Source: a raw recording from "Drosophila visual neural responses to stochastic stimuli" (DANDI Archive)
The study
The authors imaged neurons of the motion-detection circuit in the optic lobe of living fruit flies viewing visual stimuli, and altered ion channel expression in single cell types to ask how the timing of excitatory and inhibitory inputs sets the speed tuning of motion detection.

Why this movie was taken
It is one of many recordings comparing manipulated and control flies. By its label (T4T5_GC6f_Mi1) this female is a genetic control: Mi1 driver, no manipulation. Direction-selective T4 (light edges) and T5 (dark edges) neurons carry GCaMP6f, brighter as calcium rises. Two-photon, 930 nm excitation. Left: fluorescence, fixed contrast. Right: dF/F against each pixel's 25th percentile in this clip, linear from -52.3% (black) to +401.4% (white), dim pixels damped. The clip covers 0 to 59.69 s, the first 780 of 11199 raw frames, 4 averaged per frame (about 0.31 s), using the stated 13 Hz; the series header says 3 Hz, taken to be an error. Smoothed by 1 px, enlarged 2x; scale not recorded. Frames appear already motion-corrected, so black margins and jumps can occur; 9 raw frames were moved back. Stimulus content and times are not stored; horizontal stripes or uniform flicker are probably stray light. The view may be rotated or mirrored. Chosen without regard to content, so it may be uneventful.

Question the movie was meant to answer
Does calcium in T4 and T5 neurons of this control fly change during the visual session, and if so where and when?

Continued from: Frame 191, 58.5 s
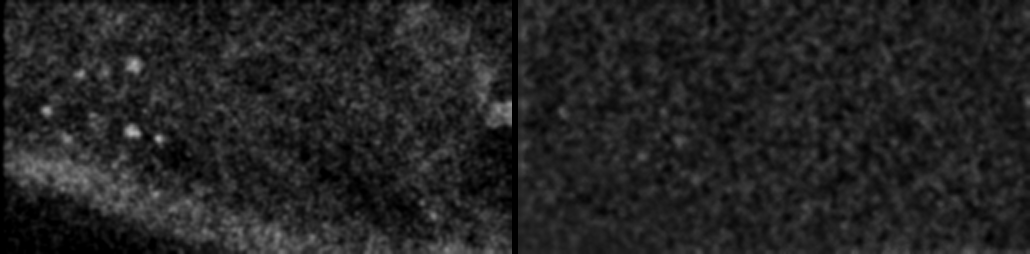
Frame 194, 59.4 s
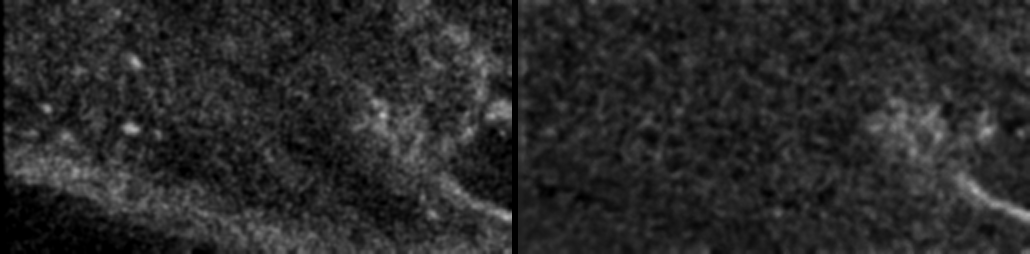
A fifth T4/T5 response begins just before the clip ends, so my list of four episodes needs extending. At 58.8 s the tissue is still at rest. By 59.1 s one thin fibre near the band's dimmer end shows faint dF/F, and by 59.4 s the same fibre is strongly calcium-loaded over a longer stretch, while a broad group of fine clumps beyond its inner end has switched on. Fluorescence rises in both and the main resting spots barely move, which argues against a focus shift or brain movement.

The fibre points into the clumps, as expected if it feeds their branches, though the join is faint and several cells may overlap. The band shows little dF/F, so it has not clearly joined.

This start recalls the first wave's at 11.1 to 11.7 s, in the same region, so a similar edge may be entering the same columns. Whether activity now travels toward the resting spots cannot be judged.

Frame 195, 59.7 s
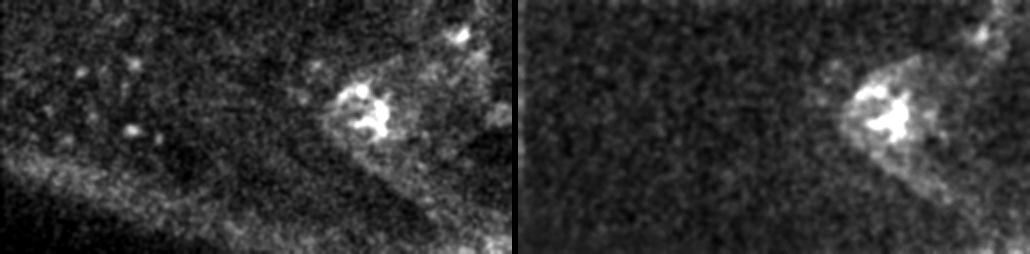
The fifth T4/T5 response now clearly travels. Within about 0.3 s the thin fibre active at 59.4 s returns nearly to baseline, and a roughly parallel one nearer the resting spots becomes calcium-loaded. The broad haze of clumps gives way to a compact, looped cluster shifted the same way, much of it above the display limit. The resting spots hold still, so activity is passing between cells.

The band also begins to respond in the corner at its dimmer end, where the first wave entered. Cluster, fibre and band are thus active together again, supporting linked columnar processes, although the fibre only fades toward the band. A separate clump near the tissue edge is active too.

The course repeats the first wave's almost exactly, 48 s later, and opposes the third's, so edges probably crossed these columns in opposite directions and this is probably the first stimulus returning. Different T4/T5 subtypes may have answered each direction, but this is unproven. The clip ends before this response peaks or recovers with any certainty.

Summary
T4 and T5 compare fast excitation with offset inhibition from neighbouring points in visual space, so they respond best to edges of the right contrast moving in their preferred direction. Here they rested near baseline calcium, interrupted by five brief, travelling episodes. From about 11.1 to 14.5 s, activity passed along the neuropil band from its dimmer end to the stretch beneath the resting spots, with fibres and outer clumps joining in. From 22.5 to 24.9 s, different neurites were recruited in turn, moving away from the band, which joined only weakly in that same stretch. From 32.3 to 35.7 s, activity retraced the first wave's path in reverse, and its starting stretch reactivated at 34.8 s. From 45.8 to 47.7 s, activity retraced the second response in reverse. From 59.1 s, a fifth response repeated the first until the clip ended. The first four ended in recovery. Successive drive from moving edges followed by calcium clearance is the likeliest explanation. No stimulus record confirms it, but other flies in the dataset respond at nearly the same times, so the episodes probably follow the stimulus rather than arising spontaneously.

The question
Yes: calcium changes strongly, briefly and locally. It rises in band neuropil, parallel fibres and compact outer clumps, at about 11.1–14.5, 22.5–24.9, 32.3–35.7, 45.8–47.7 and 59.1–59.7 s. Frames at 11.7–13.5, 23.1–24.6, 32.9–34.8, 46.2–47.4 and 59.4–59.7 s show activity passing between neurites while the resting spots stay nearly in place; 50.8–58.5 s shows rest. The displaced frames at 32.3–32.6 s are not reliable alone, and the spots stay dim until about 34 s, so the plane had probably shifted in depth. The process at 38.8–45.5 s may be a focus change or calcium in one neurite. The movie answers where and when clearly for this plane and minute, but only partly overall: stimulus, direction tuning, T4 versus T5 and lobula plate layer remain unknown.

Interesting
1. Band, fibres and outer clumps often advance together (12.9, 33.2–34.2, 59.7 s). They may be linked parts of columnar T4/T5 cells, perhaps band dendrites and terminal clumps, although the fourth response had no clear band activity and the second very little, so other cells or planes contribute. Moderately sure. Sparse labelling with a volume stack would test it.

2. The responses form two mirrored pairs: the third reverses the first, and the fourth reverses the second. The fifth repeats the first 48 s later, and a control fly with the Tm3 driver shows the same pairing and repeat. This suggests edges in four directions shown in turn, probably answered by different subtypes. Fairly sure of the order, unsure of the subtypes. Aligned stimulus records, separate T4 and T5 drivers and layer-resolved imaging would test this.

3. The band stretch beneath the resting spots is where the first wave stops and fades (14.2 s), where the second response briefly reaches the band (24.0–24.6 s), and where the third starts, reactivates and fades without travelling (35.4 s). It may view the display's edge, or an edge may have stopped or been cut off there. The reuse is clear, the cause a guess. Receptive-field mapping, then moving the display, would separate these.

